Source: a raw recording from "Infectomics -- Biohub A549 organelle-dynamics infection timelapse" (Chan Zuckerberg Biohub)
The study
Live A549 human lung adenocarcinoma cells carrying fluorescent organelle reporters are filmed on Mantis, a combined label-free and light-sheet fluorescence microscope, either uninfected or after infection with Zika or dengue virus. With this marker there are 12 uninfected, 12 dengue and 6 Zika fields.

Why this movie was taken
It is one of the dengue fields (MOI 5, well B2) in a collection that allows organelle dynamics to be compared between conditions; it was not selected for what it shows. Top panel: fluorescence, green = SEC61B (endoplasmic reticulum). The archive lists a viral sensor (magenta), but this well shows only background in it, so no channel reports which cells are infected. Bottom panel: label-free phase of the same field, one plane. 50 frames, 30 min apart, from 4 h to 28.5 h after infection (taking the archive's 'hours post perturbation' as the first frame); 0.170 µm per pixel. Fluorescence is a projection that may not span the cells' whole depth, shown at fixed contrast with gamma 0.7; the brightest parts can saturate. Bleaching, drift and focus are not corrected. Other fields of this well may overlap and are not independent replicates.

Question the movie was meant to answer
Do the endoplasmic reticulum signal and the cells' appearance change over about a day after dengue virus is added, and if so, how and when?

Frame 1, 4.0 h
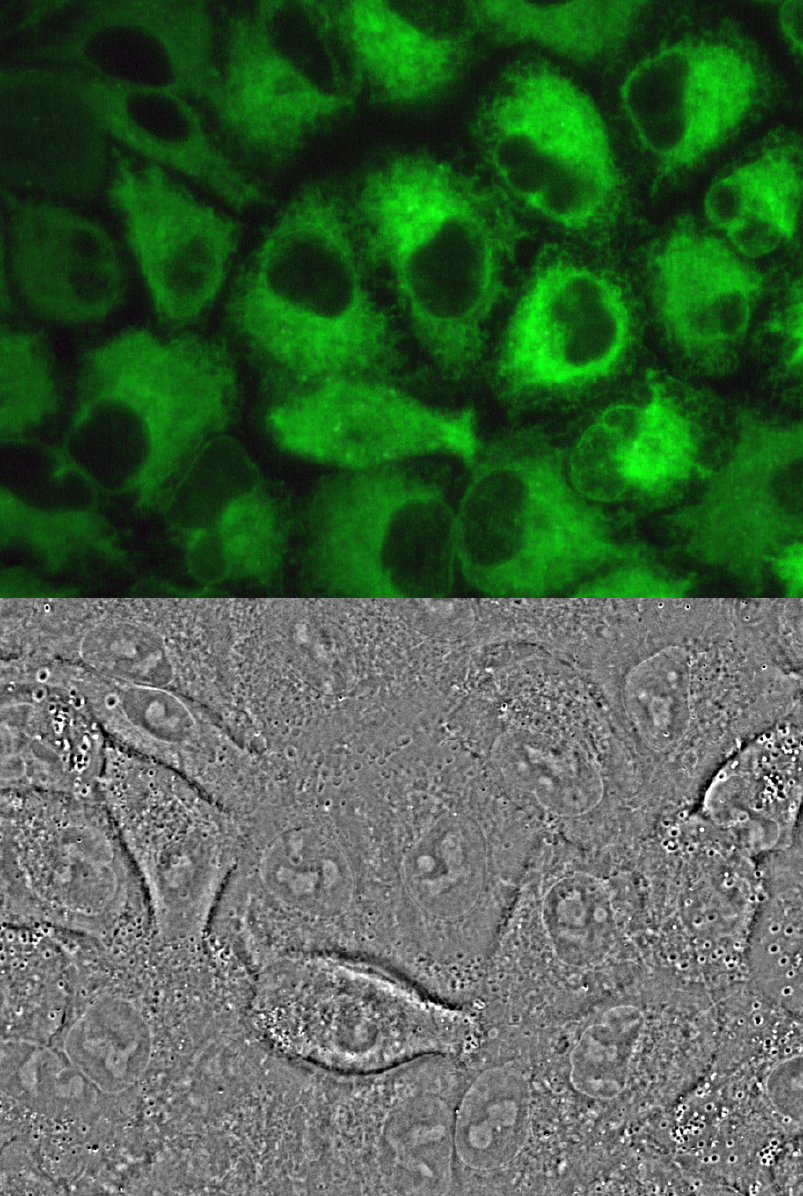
These A549 lung epithelial cells form a nearly continuous sheet, and SEC61B, a subunit of the translocon through which new proteins enter the endoplasmic reticulum, marks their ER membrane. The ER is one continuous system: SEC61B outlines the nuclear envelope, packs densely beside the nucleus and thins into a lacy network toward the cell edges, while the nuclear interiors stay dark.

Dengue depends on this organelle. In other work, its RNA is translated at the ER into a polyprotein threaded through the membrane, and viral proteins then bend ER membrane into replication vesicles, each far too small to resolve here. The movie asks whether the larger ER pattern and cell shape change as that proceeds. No channel identifies the infected cells.

At 4 h most cells look healthy: they are flat and spread, with smooth nuclear outlines and prominent nucleoli in phase. One spindle-shaped cell is thicker and less spread, and a few nuclei are lobed or indented. SEC61B brightness varies widely between neighbours, probably reflecting reporter expression and cell thickness. A few cells already hold a compact, bright ER mass against the nucleus, so that feature alone cannot be read as infection. Virus is probably only entering and starting translation, making this a useful early baseline, though not an uninfected one.

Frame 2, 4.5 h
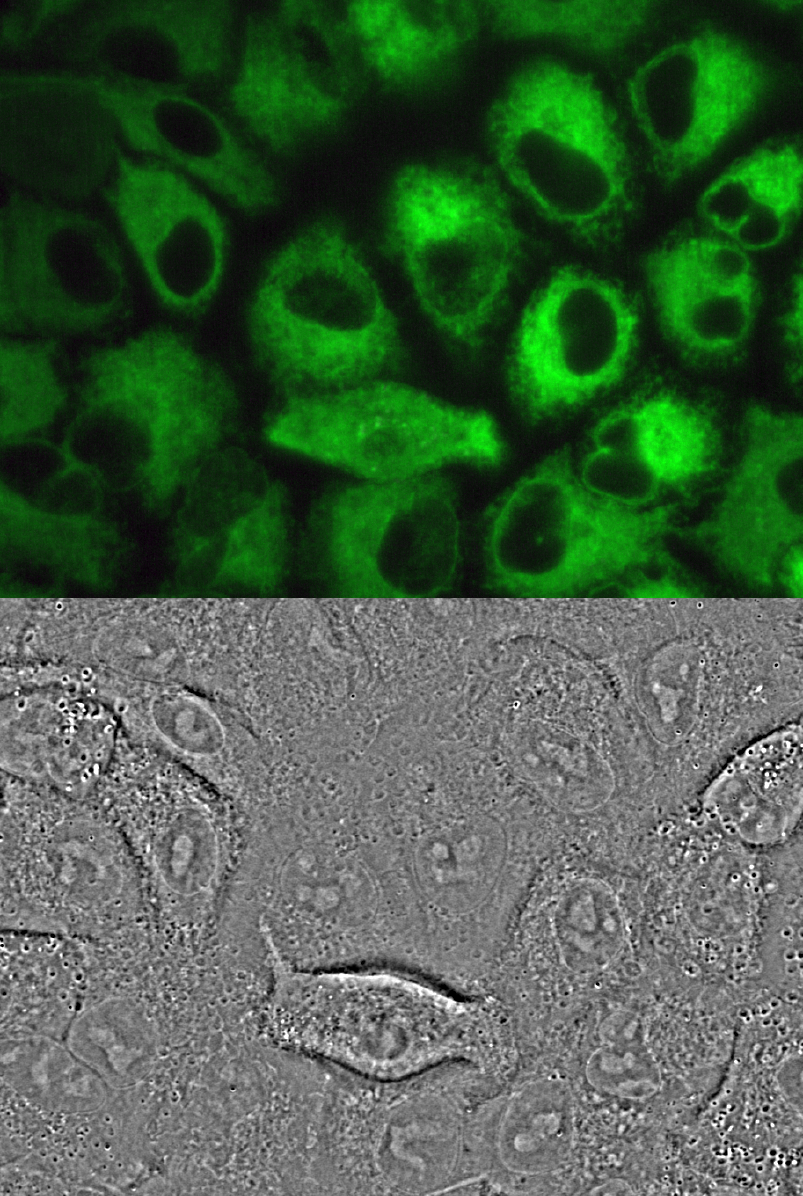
The cells remain spread and in contact over this half hour, with ordinary motility the clearest real change. The thick spindle-shaped cell keeps a thin process at one end while its opposite end pushes slightly outward in both channels, probably through actin-driven protrusion.

The ER seems to withdraw from the cell margins, as the lacy SEC61B network thins and dark gaps widen between cells. But phase shows granular cytoplasm still filling those gaps, so the cells have not retracted. Many nuclei also look cleaner and more sharply cut at the same time, and the spindle cell's nucleus emerges as a shadow. The fluorescence has therefore probably sampled a higher level, missing the thin basal ER, which argues against a synchronized collapse of the organelle.

One correction: a nucleus that looked lobed at 4 h is now a smooth oval, so some lobing depended on sampling height, although another still shows a deep envelope cleft. Nothing here points to dengue.

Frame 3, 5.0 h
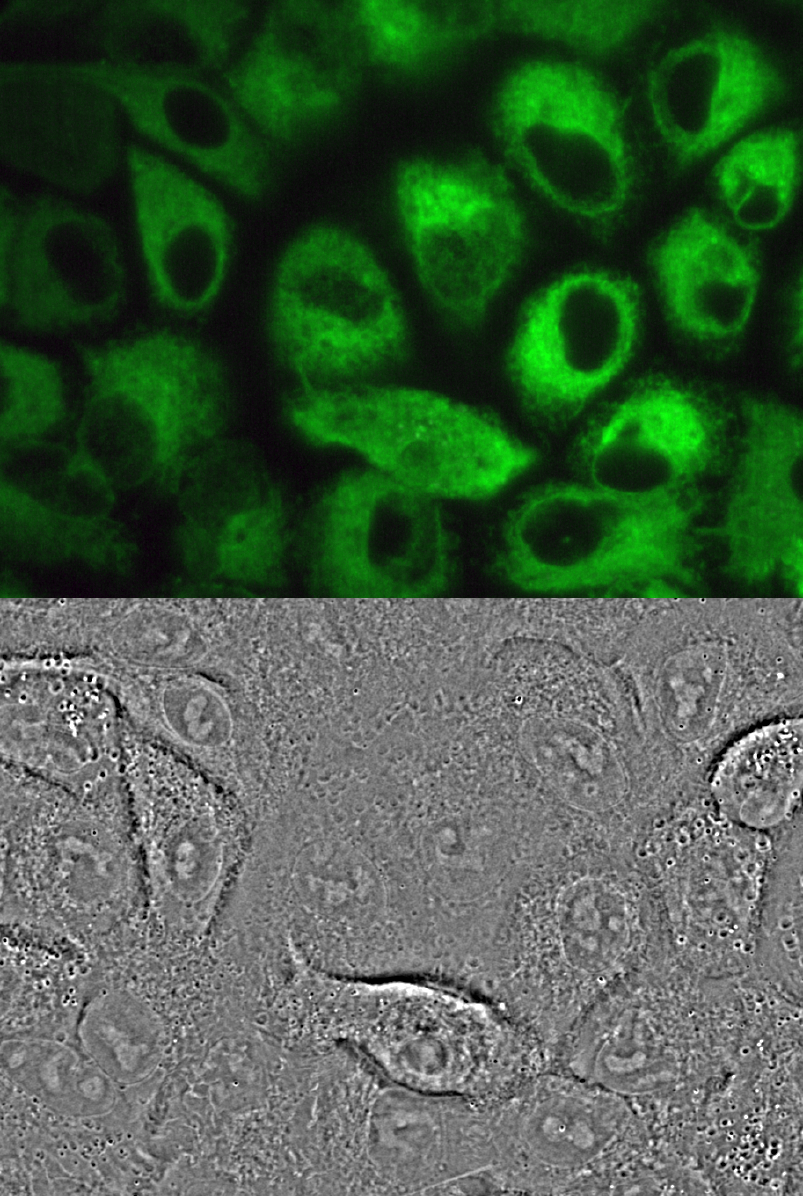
The spindle-shaped cell is now migrating across the sheet, rather than only protruding at one end. Its body and nucleus have moved toward the leading end by roughly 6–7 µm more than most neighbours. The blunt SEC61B-rich front has become a tapered tip, while the thin process still trails behind. Probably actin pushes the front and myosin contraction draws the body after it, with the ER carried along inside. A small cell with a lobed nucleus at the field's edge looks more compact and has a stronger phase rim, suggesting contraction or partial detachment, though one interval cannot settle which.

Several nuclei lose a lobe from view together: ER now covers part of the nucleus in three neighbouring cells, including the one with the deep cleft noted earlier. Marginal ER also stays faint, so a still higher sampling level is likelier than synchronized nuclear remodelling. Most other cells keep their shape and dense perinuclear ER. Motility alone does not indicate infection.

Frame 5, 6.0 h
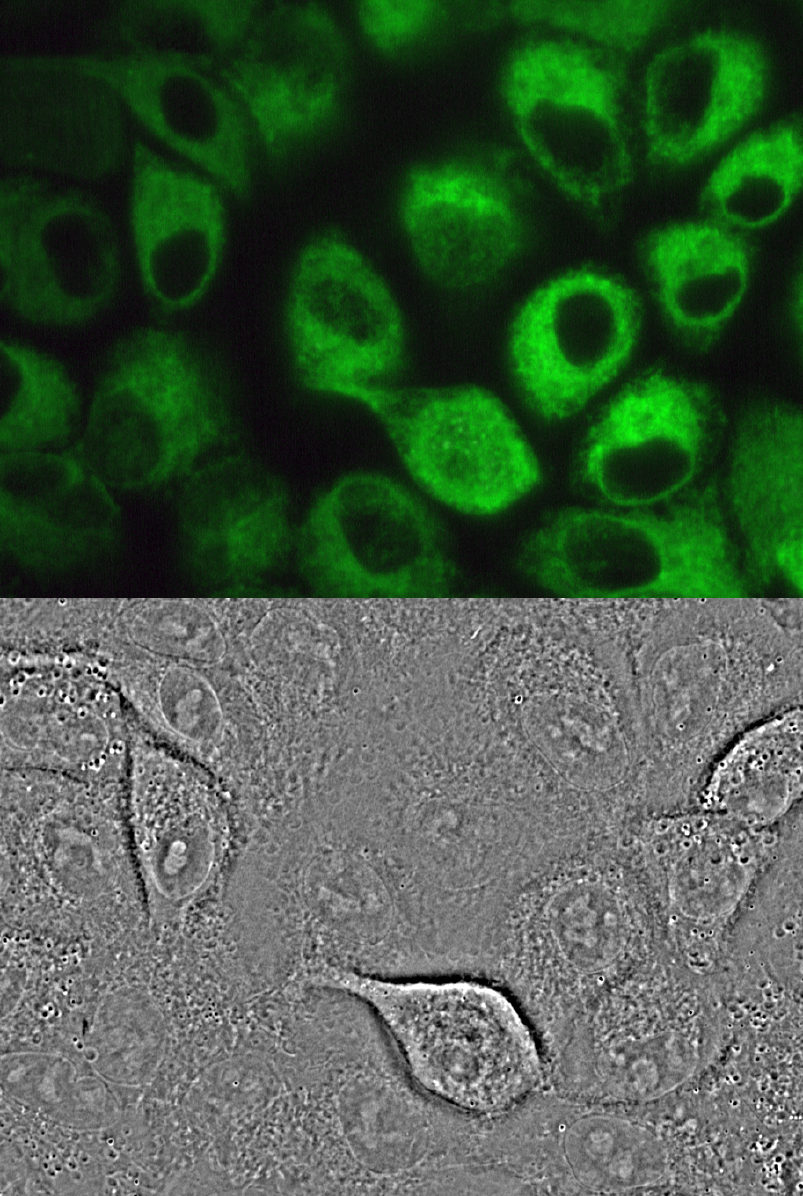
The spindle-shaped cell is now contracting more than migrating. Its front stays almost in place and loses its pointed tip, while the rear half of the body narrows and its contents gather forward, leaving a compact teardrop on a longer, thin tail. The stronger phase rim fits a thicker cell, and SEC61B now veils its nucleus. Probably myosin contraction is drawing in the body while the tail stays anchored. This revises the 5 h note: sustained migration is not established. Pre-mitotic rounding or early detachment remain possible, but neither condensed chromosomes nor blebs are visible.

The small cell at the field's edge has not rounded up further, so detachment is less likely there. Its nucleus now appears as a single oval, as does the cleft nucleus nearby, whose notch had already gone by 5.5 h. Sampling height or nuclear rotation could explain this as well as reshaping.

Elsewhere the sheet stays spread and perinuclear ER persists, with no shared change that suggests dengue.

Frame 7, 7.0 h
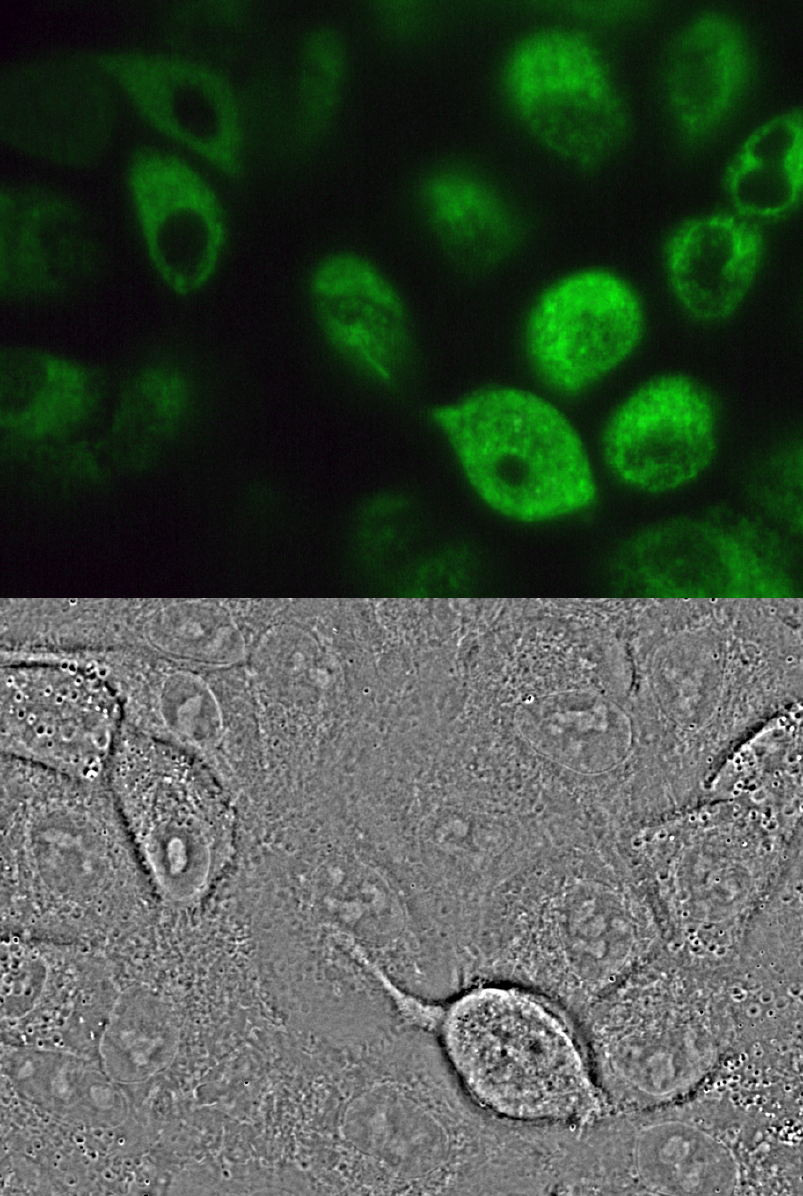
The spindle-shaped cell is migrating again: its blunt end advances and regains a small ruffled tip, mostly in the second half hour, while the body follows several micrometres relative to its neighbours. Probably actin extends the front and the anchored tail stretches under contraction. A thin SEC61B streak over the neighbouring cell coincides with this tail in phase, so ER probably reaches into the tail as it lies across that neighbour. The 6 h contraction was therefore probably a step in halting migration.

Between 6.5 and 7 h ER abruptly veils several nuclei and nearly vanishes from the flattest cells, yet phase still shows their intact nuclei and cytoplasm. A higher fluorescence sampling level explains this better than ER loss. The small edge cell's nucleus looks bilobed again, so its earlier oval did not show lasting reshaping. A dark hole in the spindle cell's ER may be part of its nucleus, or a vacuole. Nothing here indicates dengue.

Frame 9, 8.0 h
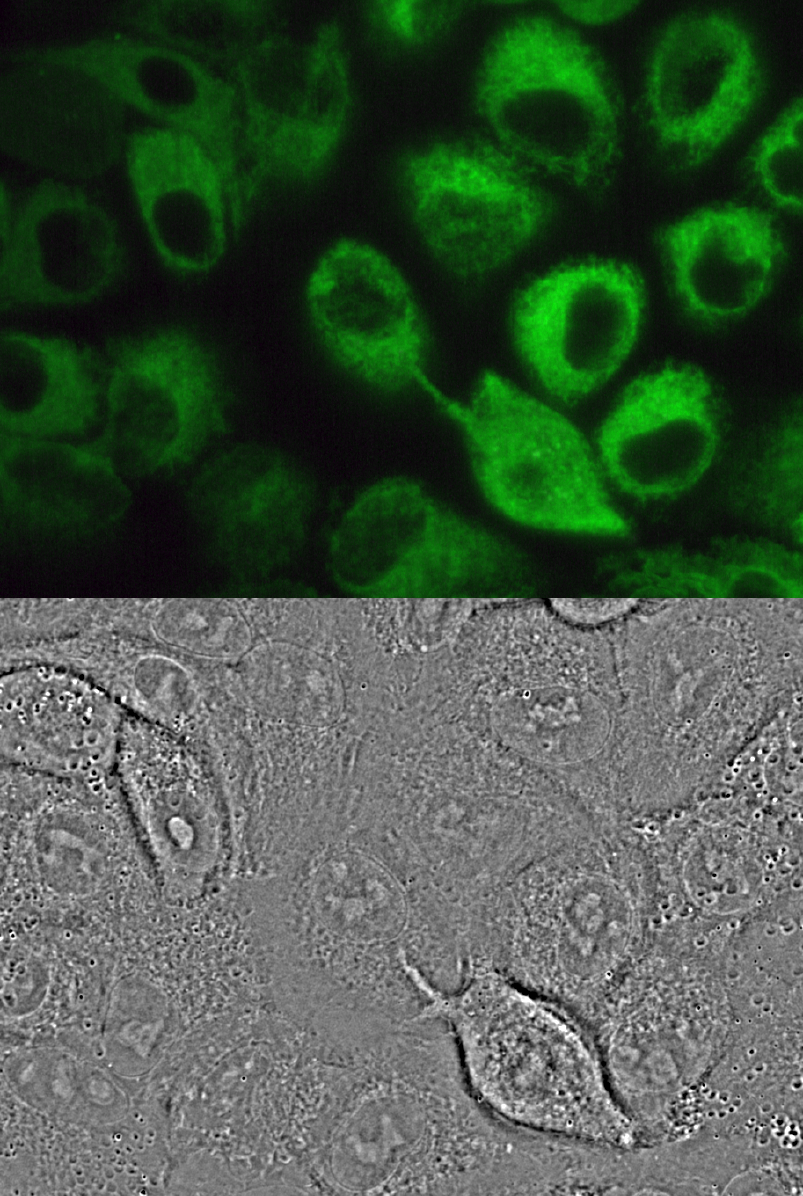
The spindle-shaped cell is now bringing its rear forward while its front still extends. The leading end advances about 7 µm into a tapered tip, and the tail's far end withdraws about 11 µm, off the neighbouring cell's nucleus to its margin. The tail shortens to a stub with fine side processes, and the body elongates. Probably myosin contraction pulls the rear in as its adhesions release, completing the step in halting migration proposed at 7 h. SEC61B now traces an unbroken strand into the tail, supporting the earlier reading that ER reaches into it.

In the flat neighbours, clear nuclear outlines and lacy marginal ER return together over the hour, so their ER was never lost; the fluorescence probably samples lower again. The spindle cell's ER hole instead fades, leaving nucleus or vacuole unresolved. The small edge cell's phase rim weakens, more consistent with spreading than detachment. A rounded cell appears at the field's top edge, possibly mitotic or loosening. Nothing points to dengue.

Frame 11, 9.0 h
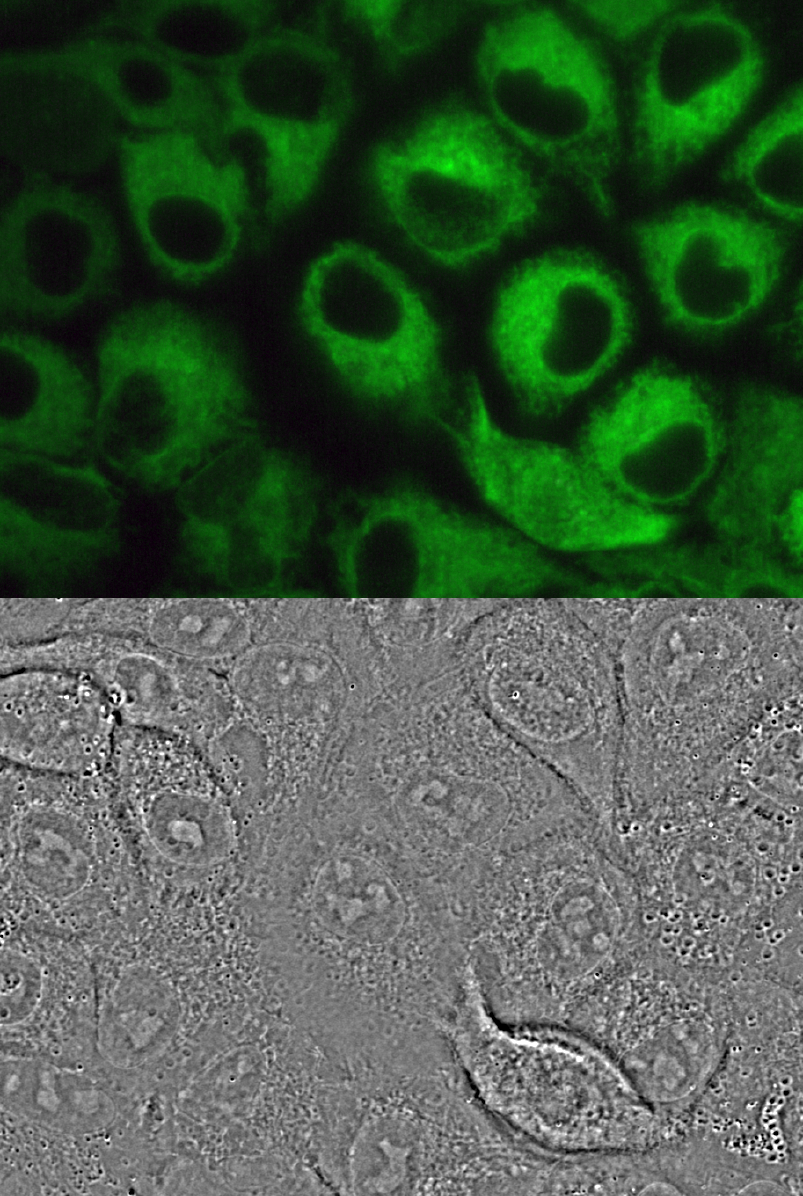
The spindle-shaped cell keeps migrating, but its rear has changed anchors. Its front advances about another 6 µm and the body curves around a neighbour, while the old tail withdraws to a fine thread. A side process present at 8 h keeps its tip nearly fixed and is drawn out as the body leaves, and SEC61B now fills it, so ER follows into it. Probably old adhesions released while these held, so the 8 h step did not free the rear completely.

Near the field's top, a flat cell gains sharp phase margins that converge on a long point, first on one side, then both, with ER reaching toward that point. It is probably thickening and polarizing. The elongated cell to its left shortens, its nucleus rounds and its rim weakens, suggesting spreading.

Veiled nuclei clear and deep notches reappear, consistent with another change in sampling height. The rounded cell at the top edge is gone by 8.5 h, its fate unknown. None of this is specific to dengue.

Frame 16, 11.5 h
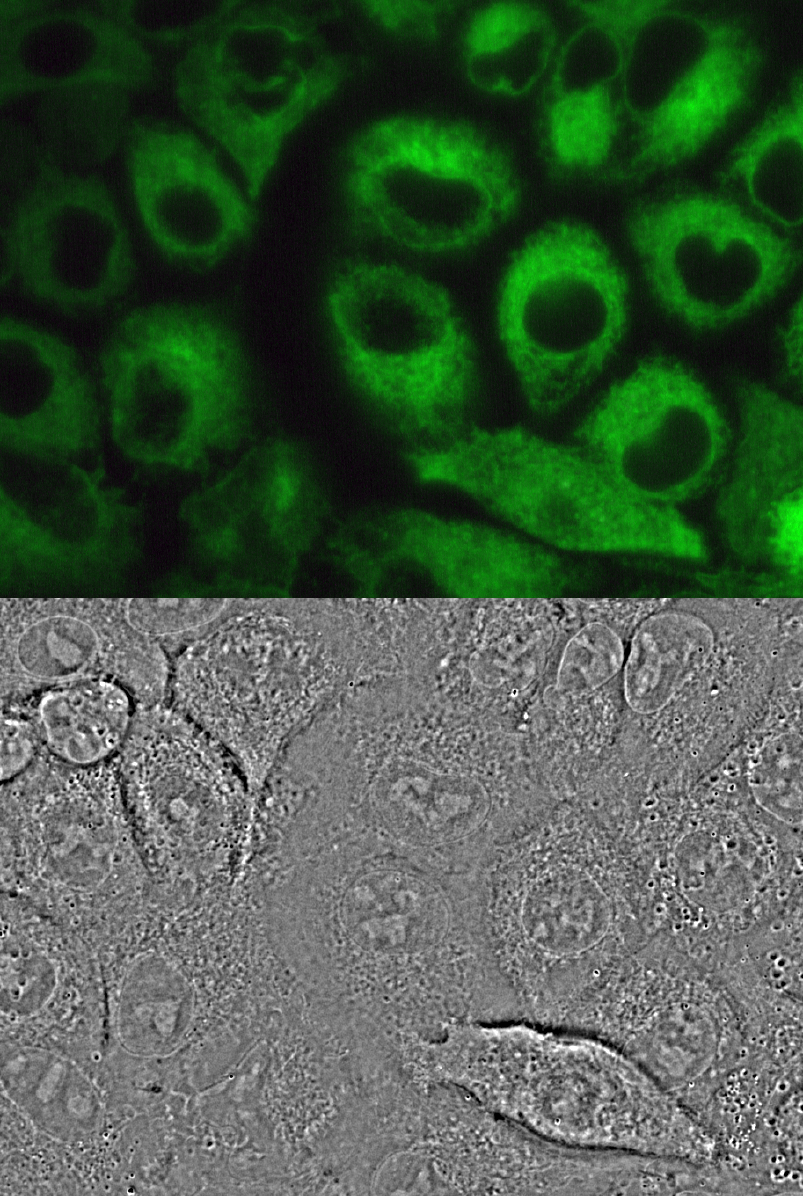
The flat cell near the field's top has divided. It is a detached-looking sphere at 9.5 h, with SEC61B around a small central region, probably the chromosomes; by 10 h two daughters lie side by side, and by 11.5 h both are flattening, with distinct nuclei ringed by ER. This corrects the 9 h note: its converging margins were pre-mitotic retraction, not polarization. One neighbour farther left now shows the same converging margins, while its nuclear outline fades in phase and SEC61B strands cross the nuclear region, so it is probably entering mitosis.

The spindle-shaped cell stops freeing its rear. Its retained processes withdraw by about 10.5 h, then that end spreads into a broad, ragged edge while the front still extends a little; probably actin now pushes at both ends, making the cell longer and flatter.

Near the left edge, a SEC61B-poor cell draws into a large round body by 10 h. From 10.5 h it is smaller, and by 11.5 h an equally SEC61B-poor rounded cell is plain beside it at the field's edge, so it probably divided too, although neither has flattened. Division shows that some cells still cycle, but their infection status is unknown, and perinuclear ER elsewhere shows no shared change.

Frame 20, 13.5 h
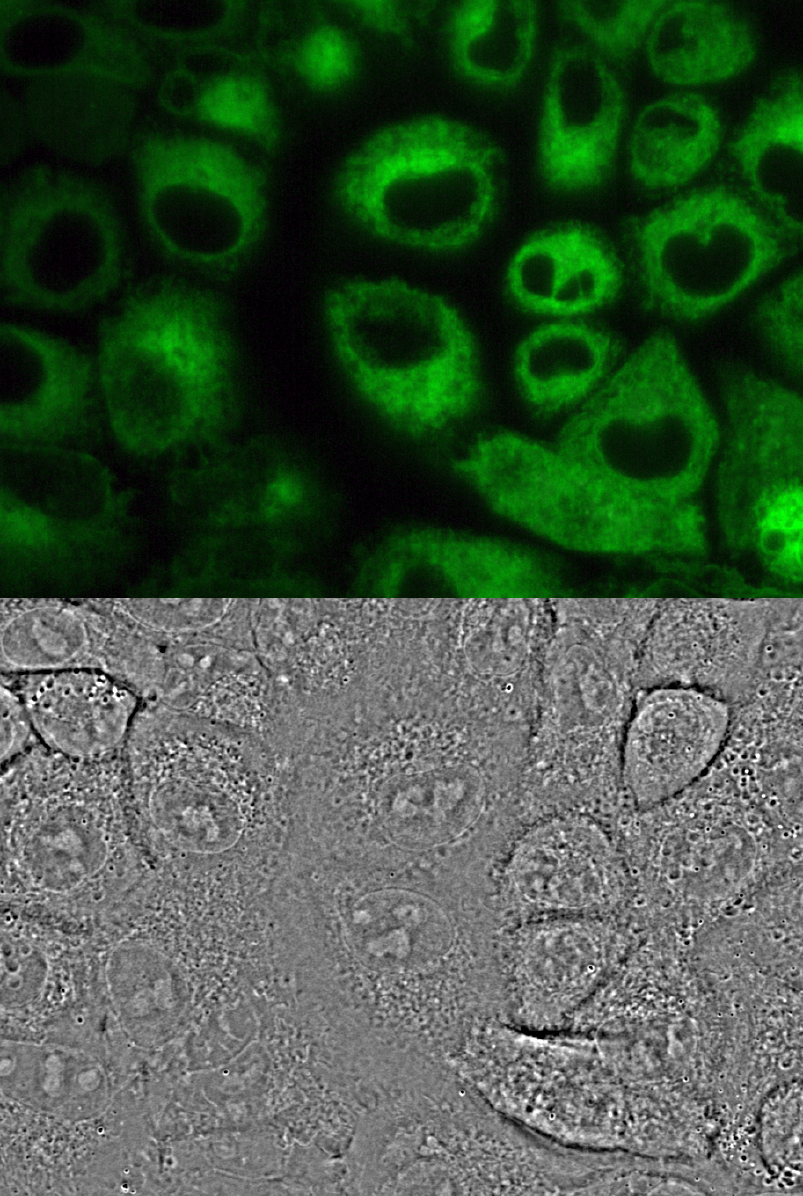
Several cells in the sheet are passing through mitosis, each within about an hour. The central cell still has a smooth interphase nucleus at 12 h. At 12.5 h it is a sphere with a bar of chromosomes across its middle and SEC61B surrounding that region, and by 13 h it is two daughters. Their nuclear spaces then enlarge as ER membrane probably re-forms the envelopes and chromatin decondenses. The upper daughter's nucleus stays split by SEC61B strands, either normal lobes or mis-segregated chromosomes. A cell near the top right follows: a sphere at 13 h, two daughters by 13.5 h.

The neighbour suspected of entering mitosis at 11.5 h is replaced by two smaller SEC61B-bearing bodies by 12 h, so it probably divided between frames.

The spindle-shaped cell's ragged end withdraws about 7 µm, so its spreading did not last. SEC61B blurs across the field at 12.5 h because of focus. Division continues without a shared ER change, but infection status remains unknown.

